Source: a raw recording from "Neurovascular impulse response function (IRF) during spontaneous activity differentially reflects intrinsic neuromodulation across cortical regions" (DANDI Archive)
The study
The authors image the dorsal cortex of awake, head-fixed mice through a wide-field microscope and ask whether the coupling between spontaneous neuronal activity and blood vessels depends on neuromodulators and arousal, and whether it differs between cortical regions.

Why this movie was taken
It is one of many resting recordings, not chosen for its content and possibly uneventful. Male Thy1-jRGECO1a mouse, 92 days old; no stimulus. One of two imaged hemispheres, front up, midline at right (the picture may be rotated or mirrored). Four simultaneous panels of the same field, left to right: neuronal calcium (jRGECO1a), norepinephrine (GRAB-NE), total hemoglobin (blood volume), deoxyhemoglobin. Brighter means more; all are changes from baseline, with fixed grey scales set for this movie. Black is outside the brain mask. 188 frames, 0-37.4 s, about 0.2 s apart, each averaging two of the original 10 Hz frames; smoothed, no motion or bleaching correction added. Single cells are not resolved; scale not recorded. Vessel outlines or dimming in panels 1-2 can be artefacts. Pupil diameter stays at 0.31-0.36 of eye diameter (run median 0.35); whisking is near its median (0.11; run maximum 1.00), except a 1.5 s mean of 0.24 at 15-16.5 s.

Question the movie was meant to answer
How do spontaneous calcium, norepinephrine and hemoglobin signals vary over time and across the cortex, and how, if at all, are they related?

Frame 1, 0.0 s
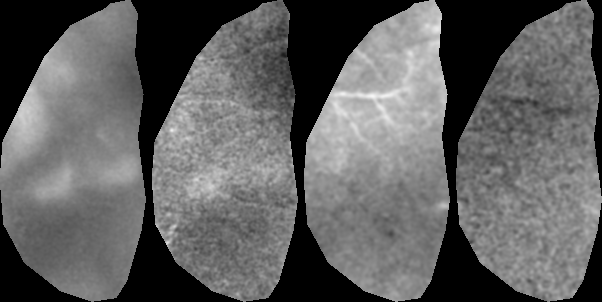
The awake mouse's dorsal cortex is a sheet of neurons fed by vessels that enter from its surface. In this line jRGECO1a sits mainly in excitatory pyramidal cells (PMC6181368), so each patch pools calcium from many cell bodies and processes. GRAB-NE reports extracellular norepinephrine, released by locus coeruleus axons in step with arousal. In other work, local activity dilates arterioles within about a second or two; the added blood volume raises total hemoglobin, and faster flow washes out deoxyhemoglobin. Norepinephrine can oppose this by constricting vessels, although reported effects on flow vary (PMC12516802). The recording asks how these signals relate without a stimulus.

The mouse is in a steady, mid-range arousal state, with a pupil slightly below the run median and little whisking. Pyramidal populations are active in separate patches: along the lateral edge, and in two spots farther back, one central and one near the midline. Norepinephrine is lowest anteromedially and somewhat higher around the central calcium patch, though signal crosstalk could add to that overlap. Blood volume is raised in the front half, most in a branching surface vessel, probably a dilated artery. Deoxyhemoglobin is low not in this artery but in a separate vessel just behind it, probably the vein draining the same territory. The anterior cortex therefore looks well perfused, but this pattern does not match the current calcium patches, perhaps because it reflects earlier activity.

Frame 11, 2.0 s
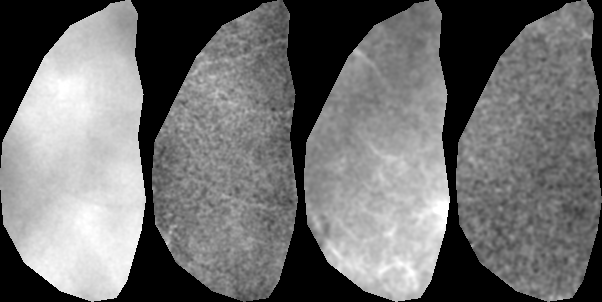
The posterior cortex is now receiving more blood, probably a vascular response to a burst of pyramidal activity about a second earlier. Calcium rose across the back of the hemisphere by 0.6 s and stayed high there at 1.0 s. Blood volume then climbed from about 1.4 s in branching posterior vessels and near the midline, while deoxyhemoglobin, which had been high there, fell by 2.0 s. That order fits arterioles dilating and faster flow washing out deoxyhemoglobin, although one sequence cannot prove the link. The anterior artery meanwhile lost its excess volume, and deoxyhemoglobin recovered around it.

Neurons change faster than vessels: calcium dropped across nearly the whole hemisphere at 1.4-1.6 s, then surged almost everywhere by 2.0 s, too recently to explain the present blood pattern. The norepinephrine signal also rose posteriorly at 1.0 s, dipped and partly recovered. Such rapid swings alongside calcium, with a steady pupil, probably include crosstalk rather than norepinephrine release alone.

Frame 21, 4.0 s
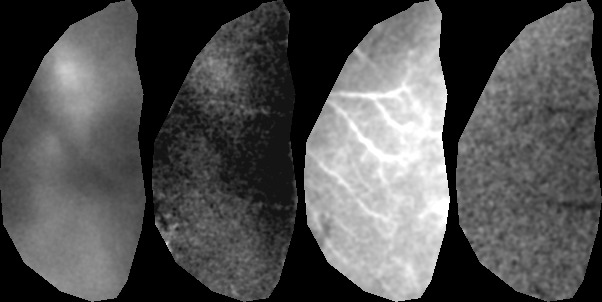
The cortical arteries are dilating across the hemisphere, probably in response to the broad pyramidal activity of the past two seconds. After the surge at 2.0 s, calcium collapsed by 2.4 s, most of all laterally, then rose strongly again in lateral and medial cortex at 2.6-2.8 s and concentrated near the midline at 3.0 s. Blood volume began climbing in vessel branches at 3.0 s, and by 3.4 s it filled arteries running from the lateral edge toward the midline, probably middle cerebral branches. It stays high at 4.0 s. A last burst crosses the back at 3.8 s, too recently to explain this filling, and has collapsed to an anterolateral patch at 4.0 s, so supply now outlasts most of the demand. Deoxyhemoglobin changes little overall, but is low in thin lines near the midline, probably veins carrying better-oxygenated blood.

The norepinephrine signal falls medially from 3.4 s and is lowest at 4.0 s, after dilation began, so this drop cannot have triggered it. It falls together with medial calcium, and what remains includes the anterolateral calcium patch, so crosstalk and absorption by the added blood may contribute.

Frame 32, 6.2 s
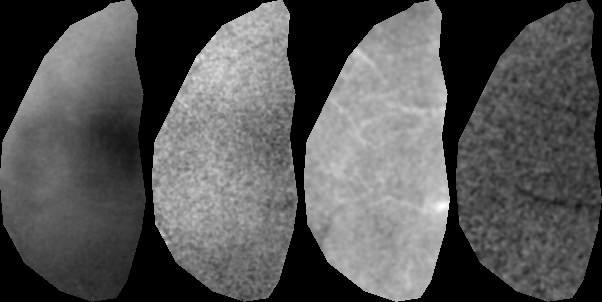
The cortical arteries are relaxing back from dilation while the oxygen-rich blood they delivered drains through veins. Arterial blood volume stays high until about 4.6 s, weakens by 4.8 s and has largely faded by 5.4 s. Deoxyhemoglobin falls most in veins leading to the midline at 4.4-5.2 s and is still low in the posterior one at 6.2 s, which fits washout after the arterial peak and supports the earlier vein reading.

Pyramidal activity spreads from a lateral patch at 4.2-4.4 s until it is even across most of the hemisphere at 4.8 s, peaks posteromedially at 5.0 s, then appears in anterolateral and lateral patches before collapsing, deepest medially. The 4.8 s pattern is a redistribution rather than a burst: average calcium barely changes from 4.2 to 5.0 s and is weaker than during the activity before 4.0 s. Arteries relaxing through it, with only a slight pause at 6.0 s, is therefore what a delayed response to total recent activity would give.

The norepinephrine signal climbs as blood volume falls and stays high at 6.2 s despite the calcium drop, so calcium crosstalk alone cannot explain it. Norepinephrine may be aiding constriction, but the pupil changes little and veins are visible in this signal, which leaves reduced hemoglobin absorption as an alternative.

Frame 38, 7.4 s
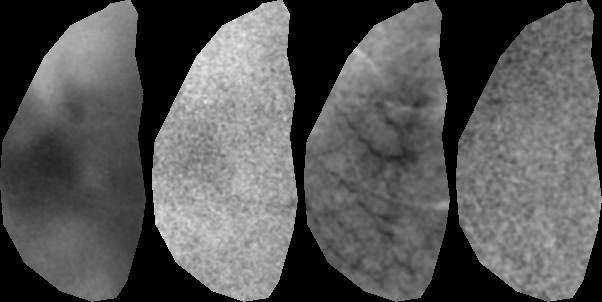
The cortical arteries are now narrowing, while blood from the earlier dilation is still leaving through the veins. Blood volume falls first in fine posterior branches at 6.6 s, then in a branching network across the central and posterior cortex, which by 7.4 s holds less added blood than the tissue around it. The posterior vein to the midline keeps its extra volume longer and fades late. Deoxyhemoglobin stays low in that vein until 6.8 s, then rises across the hemisphere by 7.2-7.4 s, as expected when flow slows and oxygen extraction catches up.

Reduced drive may contribute: the deepest narrowing is central and medial, near the calcium trough at 6.2 s. However, calcium rebounded posteriorly at 6.6 s before dropping centrally and laterally, so the match is loose.

The norepinephrine signal was already high before narrowing and becomes high almost everywhere, which suits norepinephrine-driven constriction. It still dips over the lateral calcium trough, suggesting crosstalk, and falling hemoglobin absorption could add to the broad rise.

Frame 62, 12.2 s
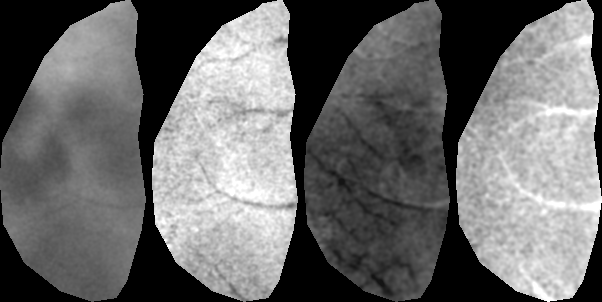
The cortical arteries constrict, briefly refill, then constrict again while norepinephrine climbs to a sustained high. The narrowing underway at 7.4 s deepens in central and posterior branches by 8.2-8.4 s, after pyramidal activity collapses almost everywhere at 7.6 s. Calcium returns centrally and posteriorly at 8.6 s and is high across the medial cortex at 9.0 s; blood volume recovers over the same second and is up broadly by 9.4-9.8 s, a plausible response. A second constriction starts anterolaterally at 9.4-9.8 s, takes in lateral and posterior branches by 10.6 s and is deepest across the hemisphere at 11.2 s. It persists at 12.2 s, easing first in front.

Veins draining to the midline carry more deoxyhemoglobin at 8.2-9.0 s, clear by 10.0 s, and fill with it again by 11.4 s. This fits slower flow leaving more time for oxygen extraction, and supports their identity as veins.

The norepinephrine signal drops at 8.2 s despite low blood volume, so reduced absorption alone cannot explain it, then peaks with calcium at 9.0 s. From 10.0 s it rises over the whole hemisphere, front included, and stays high after 11.2 s while average calcium remains below baseline. Crosstalk cannot easily produce that, so real release is plausible, although low blood volume may add to it. Because it starts after the second constriction, it could deepen or prolong the narrowing rather than begin it.

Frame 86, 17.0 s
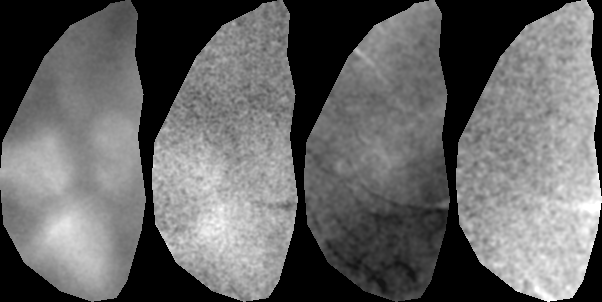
The cortex splits into a well-supplied front and a constricted back, and the centre refills late. An anterolateral artery, already recovering, widens beyond baseline and stands out from about 12.8 s; deoxyhemoglobin falls around it, and is lowest at about 14.6 s in a vein draining the front. This plausibly follows repeated anterolateral calcium peaks, the latest at 12.6 and 13.4 s. Lateral and posterior branches stay narrow through 16.2 s, and the posterior vein stays rich in deoxyhemoglobin. Central blood volume rises from 16.0 s and is clearly up by 17.0 s, after central and lateral activity at 16.0-16.6 s and as norepinephrine falls; either could contribute.

Pyramidal activity drops posteriorly at 16.2 s, then surges in posterior, lateral and medial patches by 17.0 s, just after the modest whisking increase. The posterior vessels have not yet responded.

The norepinephrine signal stays high to 15.4 s, peaking at 14.2 s, even over the dilated front, so it does not predict constriction everywhere. By 17.0 s it has fallen anteriorly but remains over the lateral and posterior calcium patches, where crosstalk may contribute.

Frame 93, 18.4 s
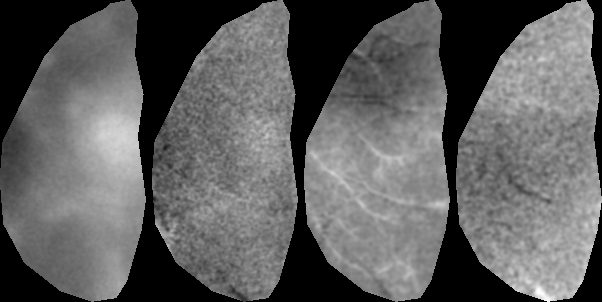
The cortex reverses its supply pattern: the back refills while the front constricts. Pyramidal activity peaks posteriorly at 17.4 s and laterally at 17.6 s, then subsides, leaving a medial patch by 18.4 s. The central artery, already filling, strengthens by 17.6 s, and lateral and posterior branches follow at 18.0-18.4 s. This is the posterior response missing at 17.0 s, and its delay of about a second fits activity-driven dilation. Deoxyhemoglobin falls first across the central cortex, then by 18.4 s in the posterior vein near the midline, as washout reaches the outflow. It remains high at the posterior edge.

Anterior branches narrow from 18.0 s, soon after anterolateral calcium drops at 17.4-17.6 s. Lost drive may contribute, as may a delayed effect of the earlier norepinephrine peak, since that signal is now low there.

The norepinephrine signal follows the calcium peaks, even moving laterally at 17.6 s, then fades as blood volume rises. Crosstalk and hemoglobin absorption could explain much of this.

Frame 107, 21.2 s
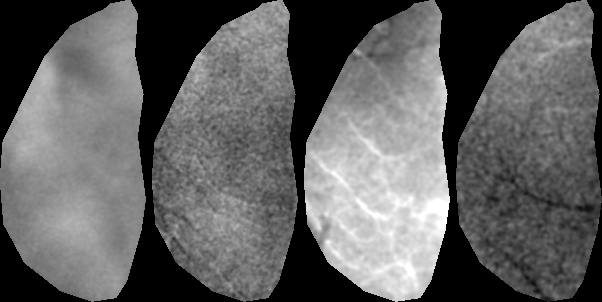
The posterior cortex is receiving its largest blood supply so far, probably in answer to nearly two seconds of repeated, synchronous pyramidal activity. Activity appears in anterolateral and lateral patches at 18.8 s, bursts across the back at 19.2 s and again, most strongly, at 19.8 s. It dips for a moment at 20.0 s, then returns over posterior and lateral cortex and stays high from 20.4 to 21.0 s. The earlier dilation had been fading until 19.8 s. Posterior arteries begin refilling at 20.2 s, fill strongly by 20.8 s, and by 21.2 s the surrounding tissue and midline hold extra blood too. Deoxyhemoglobin, which had recovered in the posterior vein by 19.8-20.4 s, falls there again, as expected from washout. The front, largely left out of the bursts, stays constricted, with deoxyhemoglobin-rich veins.

The norepinephrine signal copies the calcium patches at 18.8 s and the bursts at 19.2 and 19.8 s. It also brightens along the posterior vein when deoxyhemoglobin is low there and darkens along anterior veins when it is high, which strengthens the case for both crosstalk and hemoglobin absorption.

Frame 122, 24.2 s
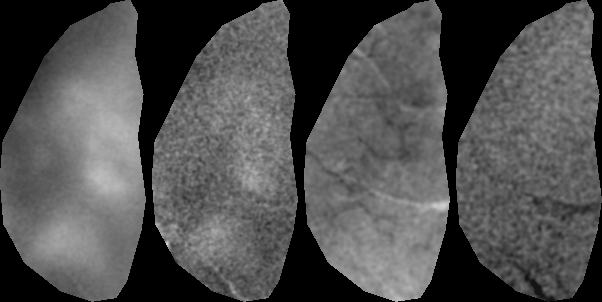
The posterior cortex drains its large blood supply, then answers a shorter pyramidal burst with a smaller, local refill. Dilation peaks at 21.6 s, reaching more anterior branches, and deoxyhemoglobin is lowest in the posterior vein at 21.6-22.2 s as washout arrives. Calcium surges at the back at 22.2 s while the arteries are already relaxing, lasts about half a second, and falls well below baseline there by 23.0 s. Arteries at the posterior edge refill by 23.2 s, about a second after the burst began, and the vein there clears of deoxyhemoglobin again by 24.2 s. The smaller refill fits the smaller drive: this burst is strong mainly at the posterior edge and follows a quiet second, whereas the previous filling answered widespread activity lasting almost two seconds.

By 24.2 s central and lateral arteries have narrowed, while the posterior vein keeps extra blood. Lost drive is plausible, since calcium was low over most of the hemisphere at 23.4-23.6 s. Norepinephrine is a poor explanation: its signal only returns to baseline at 22.6 s, then falls with calcium to a deep low at 23.6 s, before the narrowing. By 24.2 s it copies renewed medial and posterior calcium patches, so crosstalk may contribute.

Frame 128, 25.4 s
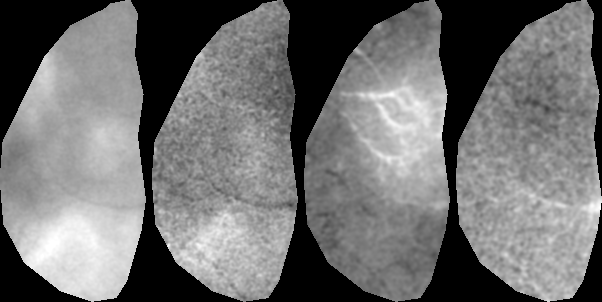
The cortex shifts its blood supply forward: arteries of the anteromedial and central cortex dilate while the back gives up its earlier surplus. After a brief broad dip at 24.4 s, pyramidal activity builds strongly across the central and medial cortex at 24.6-25.0 s, beside a deep lateral trough. The arteries there begin filling at 24.8-25.0 s, and by 25.4 s their branches and surrounding tissue are full. This is quick for a response to the 24.6 s surge, so the medial activity already present at 24.2 s probably helped start it. Deoxyhemoglobin has just begun to fall around them.

Lateral and posterior branches are narrow at 24.6-24.8 s, and the posterior vein turns from poor to rich in deoxyhemoglobin by 25.0-25.2 s, as expected from slower flow. Calcium surges posteriorly at 25.2-25.4 s, too recently for a vascular answer.

The norepinephrine signal follows calcium from medial to posterior patches and darkens along that vein, again suggesting crosstalk and absorption.

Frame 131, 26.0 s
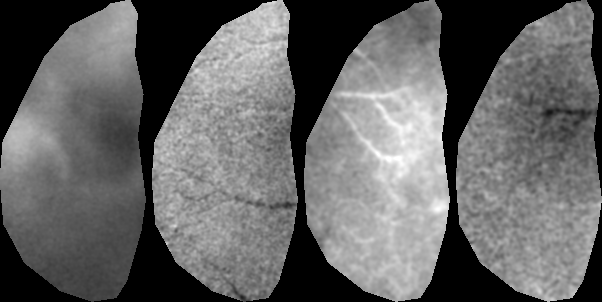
The posterior cortex is starting to refill after its pyramidal burst, while the burst itself collapses. Calcium stays high across the back at 25.6 s, falls over nearly the whole hemisphere by 25.8 s and is lower still posteriorly at 26.0 s. The deepest trough passes from lateral to central-medial cortex as a lateral patch recovers, perhaps a brief, shifting lull in network firing. Fine posterior branches begin filling at 25.8 s, roughly half a second after the burst began, which fits the start of activity-driven dilation.

The anteromedial arteries stay wide, and the vein draining them to the midline clears progressively of deoxyhemoglobin, the expected washout. The posterior vein loses about half of its excess by 26.0 s.

The norepinephrine signal rises anteriorly at 25.8-26.0 s while calcium there is lower than before and blood volume does not drop, so neither crosstalk nor reduced absorption easily explains it; real release is possible. It stays dark along the posterior vein, which still holds more deoxyhemoglobin than its surroundings, as incompletely corrected absorption would predict.

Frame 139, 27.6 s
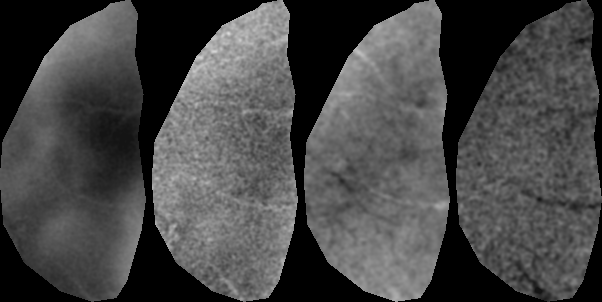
The cortex flushes with oxygen-rich blood, then its arteries constrict. Posterior branches join the anteromedial dilation at 26.2 s, about a second after the posterior burst began, supporting activity-driven filling. Arterial volume is fading by 26.6 s, while deoxyhemoglobin falls across the hemisphere, lowest around 26.8 s, as washout spreads through tissue and both midline-draining veins. The posterior vein keeps extra volume after the arteries fade and is still poor in deoxyhemoglobin at 27.6 s, when lateral and central branches are narrow and tissue levels are recovering.

Arterial relaxation follows the calcium collapse of 25.8-26.2 s, so lost drive is plausible. Calcium then returns in scattered patches, strengthens anterolaterally at 27.4 s, and falls deeply across the central-medial cortex by 27.6 s.

The norepinephrine signal is low centrally and posteriorly as relaxation begins, and rises broadly only at 27.4 s, too late to start it; the earlier anterior rise might have contributed there. Veins bright in this signal, despite their extra blood, again suggest that deoxyhemoglobin absorption matters.

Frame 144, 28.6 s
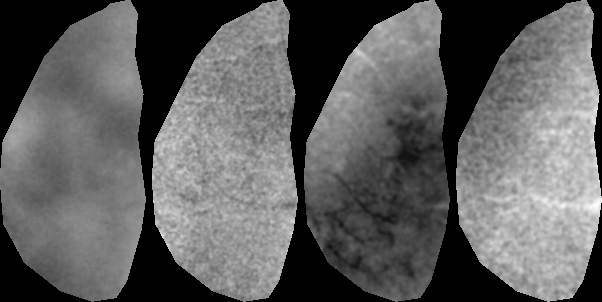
The cortex swings from flush into a strong constriction, centred medially and spreading through the posterior arterial branches. Locally it is about as deep as at 8-11 s, but it covers less of the hemisphere. Narrowing strengthens from 27.8 s and is pronounced by 28.2-28.4 s. Deoxyhemoglobin rises through the tissue from 28.0 s, and the posterior vein turns from poor to rich by 28.4-28.6 s. Since total hemoglobin is falling, this means less oxygenated blood, as expected when inflow slows while oxygen use continues.

Lost pyramidal drive fits the medial core, where calcium was lowest at 27.6 s and again at 28.4 s, but explains the posterior constriction less well. Between those troughs a strong lateral burst peaks at 28.0 s and collapses by 28.2 s. Lateral and anterolateral cortex keeps its blood, perhaps helped by this activity.

The norepinephrine signal copies the lateral burst, then fades as blood volume drops, so reduced absorption cannot explain that fade. Its 27.4 s rise only reached baseline, so a large constricting effect is unlikely. The posterior vein again turns from bright to dark in this signal as deoxyhemoglobin returns, supporting absorption there.

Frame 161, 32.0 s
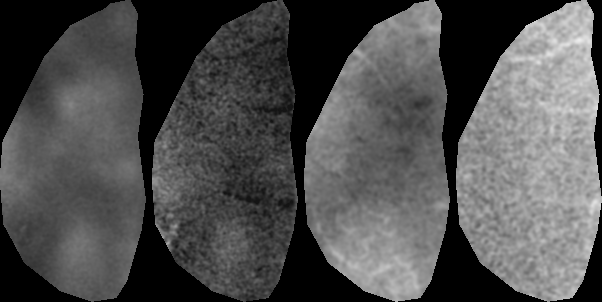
The cortex recovers from its constriction, and the back then becomes well supplied. Narrowing is deepest in the medial core at 29.2 s, eases by 29.8 s and is largely gone by 30.4 s, except along the posterior vein. That vein stays low in volume and rich in deoxyhemoglobin until about 30.8 s, then clears by 31.4 s, as expected when renewed inflow reaches the outflow last.

Pyramidal cells fire anterolaterally at 29.2 s, then very strongly in lateral and central cortex at 29.6-29.8 s. The first refilling accompanies the start of this burst and so probably began without it, though the burst may have sustained it. Blood volume rises by only about 1 µM laterally, to roughly half of what the delayed response seen so often elsewhere would give, a sign of variable coupling. Posterior activity from 30.4 to 31.4 s precedes branching posterior dilation at 31.4-32.0 s, a plausible response.

The norepinephrine signal copies the lateral burst, reaching its highest level there in seconds, then falls broadly by 32.0 s, even anteromedially where blood volume remains low. High norepinephrine during the burst could have blunted the lateral dilation. Its fall could aid the later recovery, but vessels refilled first and calcium is also low. The posterior vein's dark outline in this signal fades as its deoxyhemoglobin clears, as absorption would predict.

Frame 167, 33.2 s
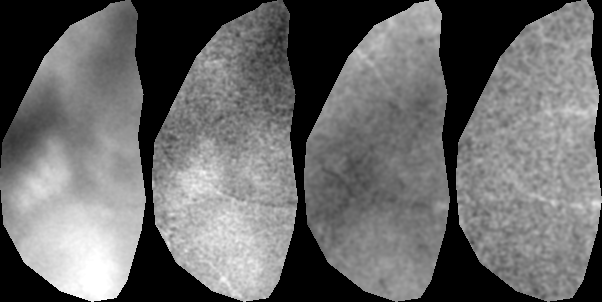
The cortex evens out its blood supply from back to centre, then begins constricting laterally while a new pyramidal burst builds. Calcium rises in a central-medial patch at 32.2 s, peaks there at 32.4 s, and spreads posteriorly by 32.6 s, while an anterolateral patch stays active from 32.4 to 33.0 s. After a deep lateral-to-medial trough at 33.0 s, calcium surges across the back and in a lateral patch at 33.2 s. The medial blood deficit fades by 33.0-33.2 s, a plausible answer to the medial activity, and anterolateral blood volume starts to climb at the same time.

Posterior arteries relax from 32.6 s despite renewed calcium there, so the response to it is delayed or weak. Posterior tissue nevertheless loses deoxyhemoglobin, a late washout from the earlier dilation. Lateral branches narrow from 32.8 s, after local calcium falls, so lost drive is plausible. The anteromedial and posterior veins become rich in deoxyhemoglobin by 33.0-33.2 s, as slower flow would predict.

The norepinephrine signal copies the medial, then lateral and posterior calcium patches, so crosstalk is likely. Its broad rise at 33.2 s comes too late to start the lateral narrowing.

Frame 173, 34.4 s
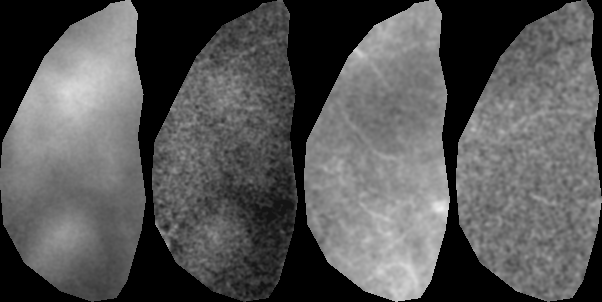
The cortex refills in three places in turn: the anterolateral front, then the back, then the lateral arteries. The front fills first, peaking at 33.6 s and fading by 34.2 s, a plausible answer to the anterolateral activity that lasted until 33.0 s. Fine posterior branches begin filling at 33.6 s and are distinct by 34.0 s, a delay after the 33.2 s burst that again fits activity-driven dilation. Pyramidal activity leaves the back, appears medially at 33.4 s, and shifts from the lateral patch to the lateral edge, peaking at 34.0 s. Lateral narrowing eases from 33.8 s and is gone by 34.2-34.4 s, plausibly in response to the lateral activity that began at 33.2 s. The posterior vein stays rich in deoxyhemoglobin until 34.0 s, then clears as washout reaches it; blood volume rises at its midline outlet.

The norepinephrine signal copies the posterior, medial and lateral calcium patches, then falls broadly by 34.4 s, darkest near that outlet. Absorption by added blood is likely there. Anteriorly it stays low despite renewed calcium, so crosstalk does not set its level alone; reduced release may also be favouring dilation.

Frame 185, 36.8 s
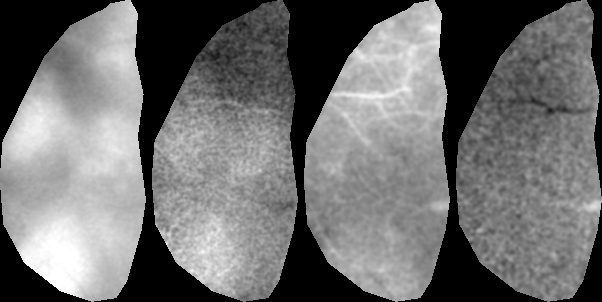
The cortex moves its blood supply forward again: the anterior artery dilates strongly while central and posterior vessels narrow back toward baseline. Pyramidal activity in an anterior patch at 34.8 s gives way to a brief, nearly hemisphere-wide lull at 35.0 s, then to a strong anterior and lateral burst at 35.2-35.4 s. The anterior tree starts filling at 35.6-36.0 s and peaks at 36.4-36.6 s, about a second after the burst, which fits activity-driven dilation. Deoxyhemoglobin first falls across the whole hemisphere, lowest at 35.2 s and clearest in the posterior vein, a late washout from the previous dilation. The anterior vein is already low at 35.4 s and clears further by 36.8 s as its own artery fills, while the posterior vein's midline outlet is rich again as inflow there has slowed.

Central and posterior narrowing follows low calcium there at 34.8-35.0 s and overlaps a broad norepinephrine rise from 35.2 to 36.0 s. The narrowing had begun before that rise, so lost drive is the simpler cause. The rise includes the front, where arteries nevertheless dilate; local activity may override constriction. The later anterior fall could reflect absorption by added blood. By 36.8 s pyramidal cells surge posteriorly, laterally and medially, too recently for a clear vascular answer, and the norepinephrine signal copies the posterior patch.

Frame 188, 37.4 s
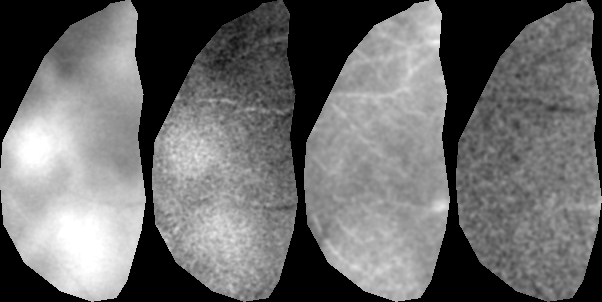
The posterior cortex starts refilling while the anterior artery relaxes, so blood supply shifts backward as the recording ends. Fine branches at the posterolateral edge fill from 37.0 s and the surrounding tissue follows by 37.4 s. This plausibly answers the posterior burst seen at 36.8 s, though so early a start suggests that earlier activity helped. Deoxyhemoglobin falls at the posterior vein's midline outlet, while the anterior vein regains some as the front's washout fades.

Pyramidal activity drops by 37.0-37.2 s, then surges again at 37.4 s in lateral and posterior patches, leaving the anteromedial cortex quieter. The recording ends before vessels can answer this second surge.

The norepinephrine signal copies both new patches, so crosstalk is likely. It stays low in front even as the artery there relaxes, so norepinephrine-driven constriction is not supported and fading local activity is the likelier cause. The anterior vein stays bright in this signal while it remains poor in deoxyhemoglobin, as incompletely corrected absorption would predict.

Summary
Cortical pyramidal cells fire in shifting patches that usually rise and collapse within about half a second. Surface arteries widen about a second later, adding blood, and veins then clear of deoxyhemoglobin as faster flow reaches them. This is clearest after the posterior activity at 0.6-1.0, 17.4 and 19.2-21.0 s and the anterior burst at 35.2 s. When arteries narrow, blood volume falls and veins become rich in deoxyhemoglobin, broadly at 7.4-8.4 and 10.6-12.2 s and medially and posteriorly at 28.2-29.2 s.

The supply is regional: the front was favoured at 0.0, 14.6 and 36.4 s, the back at 18.4-21.6 s, the anteromedial cortex at 25.4 s. The norepinephrine signal copies fast calcium patches, but also changes slowly, staying high at 10.6-16 s while calcium and blood volume were low. The pupil stayed within a narrow range.

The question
All the signals fluctuate without a stimulus. Calcium leads blood volume by 1.2-1.4 s (hemisphere r = 0.66), and deoxyhemoglobin falls 0.4-0.8 s after blood volume rises (r = -0.85). One fixed, delayed response to local calcium predicts over 80% of blood-volume variance posteriorly, in stretches left out of the fit, about 60% laterally, 40% anteromedially and almost none anterolaterally. It covers the smaller refill after 22.2 s and the lack of dilation after 4.8 s, but not the weak lateral response to the 29.8 s burst.

Norepinephrine has two relations. Quickly, it follows calcium without delay, by about 0.2% per 1%. In a similar two-colour system crosstalk was 3-9% (PMC11177117), so crosstalk may be only part of this, though this instrument is not calibrated here. Slowly, over about five seconds, it opposes blood volume (r = -0.83) and calcium (-0.59). Adding it improves prediction of blood volume slightly laterally at the back and in the anterolateral front, and little elsewhere. Vessel outlines mirror hemoglobin, so absorption remains a confound. One recording cannot establish causation.

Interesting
1. Coupling looks strong at the back and weak in the anterolateral front, which still dilated under high norepinephrine at 14.6 s. Differences in sensitivity to norepinephrine, or arteries fed from outside the view, could explain it. Confidence is moderate within this clip. Comparing regional responses across many runs, then blocking adrenergic receptors, would test this.

2. Front and back exchanged blood supply at 17.0-18.6 and 36.4-37.4 s. Competition for shared inflow seems unlikely: over the whole clip both rise and fall together (r = 0.49, and 0.21 after removing local calcium), so alternating activity is the simpler cause. Confidence is moderate. Flow in feeding arteries during local optogenetic activation would test it.

3. The tight coupling may belong to steady arousal. In another recording of this mouse, with a whisking bout and pupil dilation, norepinephrine rose with calcium and the same prediction failed. Release during arousal could counter activity-driven dilation; movement is another explanation. Confidence is low, from two clips. Sorting many runs by pupil range would test this.

